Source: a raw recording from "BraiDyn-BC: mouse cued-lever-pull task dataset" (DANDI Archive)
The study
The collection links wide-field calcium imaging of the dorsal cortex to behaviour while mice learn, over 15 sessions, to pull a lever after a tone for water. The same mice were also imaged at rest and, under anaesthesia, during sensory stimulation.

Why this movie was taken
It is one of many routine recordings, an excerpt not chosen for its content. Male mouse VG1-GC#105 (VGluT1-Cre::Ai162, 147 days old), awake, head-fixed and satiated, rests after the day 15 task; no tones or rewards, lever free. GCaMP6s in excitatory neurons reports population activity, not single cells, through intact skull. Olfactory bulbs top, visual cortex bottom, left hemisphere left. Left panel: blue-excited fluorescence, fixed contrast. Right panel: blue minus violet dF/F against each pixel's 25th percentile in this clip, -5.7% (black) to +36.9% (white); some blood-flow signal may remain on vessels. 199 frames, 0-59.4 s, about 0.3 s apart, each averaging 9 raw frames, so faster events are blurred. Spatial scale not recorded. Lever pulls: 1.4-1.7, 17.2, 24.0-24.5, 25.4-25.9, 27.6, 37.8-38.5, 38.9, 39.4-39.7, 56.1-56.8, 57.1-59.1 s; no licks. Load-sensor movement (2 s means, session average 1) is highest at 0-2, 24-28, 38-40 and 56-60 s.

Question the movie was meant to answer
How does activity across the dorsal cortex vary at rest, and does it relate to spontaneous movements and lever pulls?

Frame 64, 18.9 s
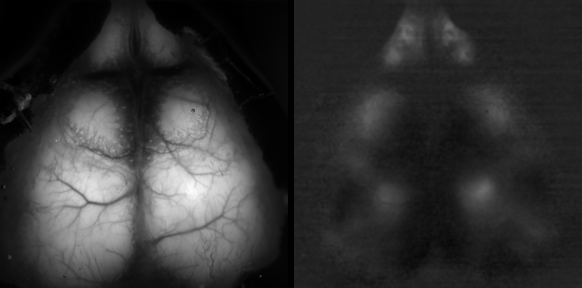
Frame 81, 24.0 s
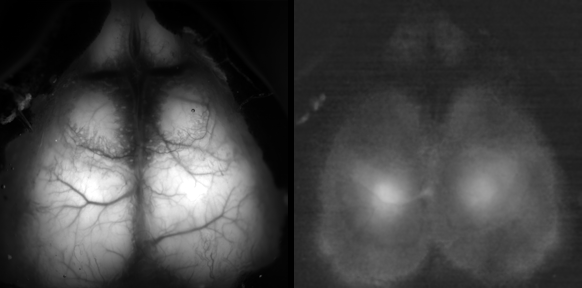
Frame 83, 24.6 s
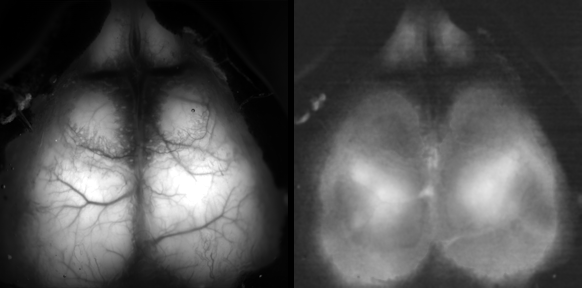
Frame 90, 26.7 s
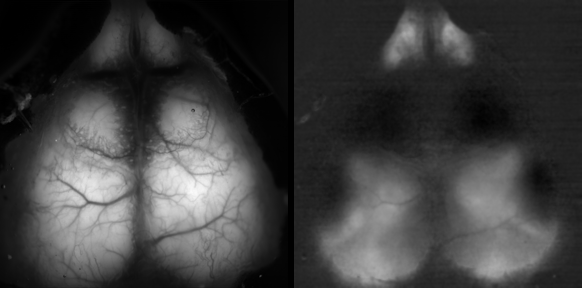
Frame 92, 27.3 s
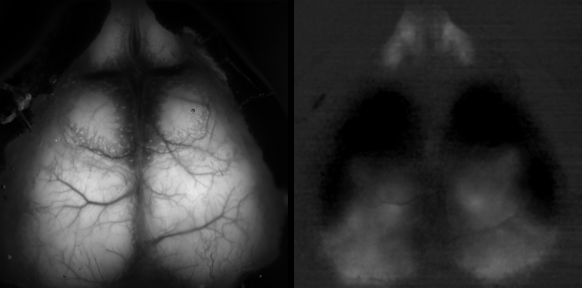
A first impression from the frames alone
Frontal cortex splits into two modules: medial strips go with the medial somatosensory foci, anterolateral frontal cortex goes with lateral cortex. Seen: at 20.1, 21.9 and 23.7 s narrow paired medial frontal strips and the paired medial somatosensory-parietal foci are active together while anterolateral frontal cortex is near or below baseline. The pairing returns at 25.2, 57.3 and 59.4 s, when anterolateral cortex has fallen but the medial strips still hold. The opposite pairing, anterolateral frontal with lateral cortex, is clear at 33.9, 42.3 and 47.4 s. Established: motor and somatosensory areas for the same body part are reciprocally connected. Inference: the medial strips may belong to a trunk-hindlimb or posture loop and the anterolateral areas to an orofacial-whisker loop. The late fading of medial motor cortex in bouts would then reflect membership of a different network rather than a slower decay. The earlier notes treat the front mainly as one region with a lagging medial part.

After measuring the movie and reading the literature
Inner frontal strips follow lateral cortex, not foci
In a resting mouse the inner and outer parts of the front of the cortex are sometimes active separately, but in all six one-minute clips examined the inner strip tracks a far-lateral patch, possibly whisker touch cortex, more closely than the medial body-sense spots the first reader linked it to.

Two limits come first. The anatomical identity of each region could not be tested: no sensory map, atlas or whisker video was available. And a clean two-module split fails outside the main mouse: after global regression the medial strip is significantly closer to anterolateral frontal cortex than to the lateral patch in 4 of 6 movies, including all three other mice.

The sighting itself is real. At 20.1, 21.9 and 23.7 s paired medial frontal strips stand about 3-7% above baseline while anterolateral cortex is within about 1% of it, and at 33.9, 42.3 and 47.4 s the order reverses. Uncorrected blue fluorescence shows the strips above anterolateral cortex at seven of seven frames checked. At 20.7 s, inside the window, both rise together.

The partner named by the reader is not supported. Across hemispheres the strips correlate 0.86 with a far-lateral patch and 0.33 with the medial somatosensory-parietal foci, the same in each half of the clip. Within the cited window the values are 0.85 and 0.15. Lateral beats focus in 6 of 6 movies from four mice; the raw bootstrap interval excludes zero in 5 of 6. In 105 of 108 factorisations the strip component loads more on the lateral patch. In all six movies the strip is tied to the lateral patch more than anterolateral cortex is.

Some measurements favour the reader. Strip-focus correlation is positive in 6 of 6 raw, always exceeds anterolateral-focus correlation, and a partial remains in 5 of 6 after removing lateral and anterolateral signals. It disappears when the sinus is also removed, but the sinus pixel follows the foci, so that may over-correct. A small limb-motor contribution is open.

The idea that late medial fading reflects network membership was tested by half-fall times. Anterolateral cortex fell first in 3 of 3 bouts here but 11 of 28 overall, so it does not generalise.

By position the lateral patch may be barrel cortex or S2, the strip whisker motor cortex, the anterolateral areas orofacial, and the foci limb or trunk. That is inference, about 65%. Bilateral barrel-motor pairing in spontaneous activity is known (PMC5328594; PMC4909937), as are its axons (abstract). In the data paper's passages I found no such analysis. Averaging and excerpting do not explain the preference for the lateral patch. What remains is a correct sighting, a wrong pairing and an ordinary likely explanation.

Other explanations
1. Reader's MS-PF posture loop, about 7%. For: MS-PF is positive raw in 6 of 6 (0.25-0.59, all frames), exceeds AL-PF in 6 of 6, is 0.35-0.65 high-passed, 0.46-0.64 in low-movement frames, and the strip-PF partial given LAT and AL is positive in 5 of 6 (up to 0.33). Against: LAT is stronger in 6 of 6; 82-100% of strip pixels prefer LAT; MS-PF is negative after global regression in 6 of 6. Global regression alone would bias it negative. A minor limb contribution stays open.
2. One frontal region with a graded medial edge, about 20% outside the main mouse. For: MS-AL 0.45-0.83 raw, and the 4 of 6 result above. Against: MS-LAT exceeds AL-LAT in 6 of 6; separate MS and AL states in main.
3. Sinus/blood flow, about 5% for MS-LAT. For: MS-sinus 0.76 in quiet frames. Against: with sinus regressed in low-movement frames MS-LAT is 0.49-0.84 and MS-PF 0.00-0.32 in 6 of 6. Adding the sinus takes the strip-PF partial to -0.26 to 0.06, but the sinus pixel itself follows PF (0.92), so this may over-correct.
4. Scattered light, about 3%. Cross-hemisphere correlations used; distant LAT beats nearer AL in main only.

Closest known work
Nearest opened: PMC5328594 (passages), anaesthetised and awake GCaMP: barrel neurons' spike-triggered maps show barrel and motor cortex in both hemispheres, called a consensus network. Same: bilateral barrel-motor pairing. Differs: spike-triggered; no medial/anterolateral frontal contrast in passages read.
PMC4909937 (passages), awake home-cage GCaMP6: barrel seeds and hindlimb seeds each give motor-cortex islands. Same: spontaneous somatosensory-motor pairing; the hindlimb link favours the reader. Differs: much of barrel cortex off the window.
PMC8514445 (passages): resting seqNMF motifs in 6 GCaMP6s mice matching known connections.
PMC5648115 (passages): awake seed maps; no whisker/orofacial split seen.
PMC5938399 (abstract only): barrel L2/3 axons to whisker S2 and whisker M1/M2.
PMC6608481 (Vanni and Murphy 2014): not openable, title and citations only.
Left as new: nothing of principle; only the counts for these six clips.

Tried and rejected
Co-brightness at single frames rejected as evidence of pairing. Global regression not relied on alone: raw, bout-excluded, high-pass, partial, sinus-regressed, split-half and bootstrap versions were run. Fading-order test failed across movies (11 of 28); its half-peak search windows overlap for neighbouring bouts, so it is crude. In rec_16130672 second half MS-LAT and MS-PF are equal (0.71, 0.70). Dropping the cited window lowers quiet MS-PF from 0.51 to 0.42 raw and from -0.01 to -0.29 after global regression.

Could processing produce it? Averaging to 0.3 s hides lags but would not favour LAT over PF. The per-pixel 25th-percentile baseline sets what counts as above or below zero, so single-frame signs are soft; correlations are unaffected. The display floor clips AL and MS together at 27.3 s, which can raise MS-AL. A 60 s excerpt holds few bouts; halves agree in main. Violet subtraction is not the cause in main: uncorrected blue gives MS-LAT 0.85, MS-AL 0.68, MS-PF 0.54, the last higher than the corrected 0.33. Blue was not checked in the other movies. ROIs in other mice were placed by outline, not registered.

Not run: atlas/sensory-map alignment, body or whisker tracking, full-length sessions, separate violet channel.

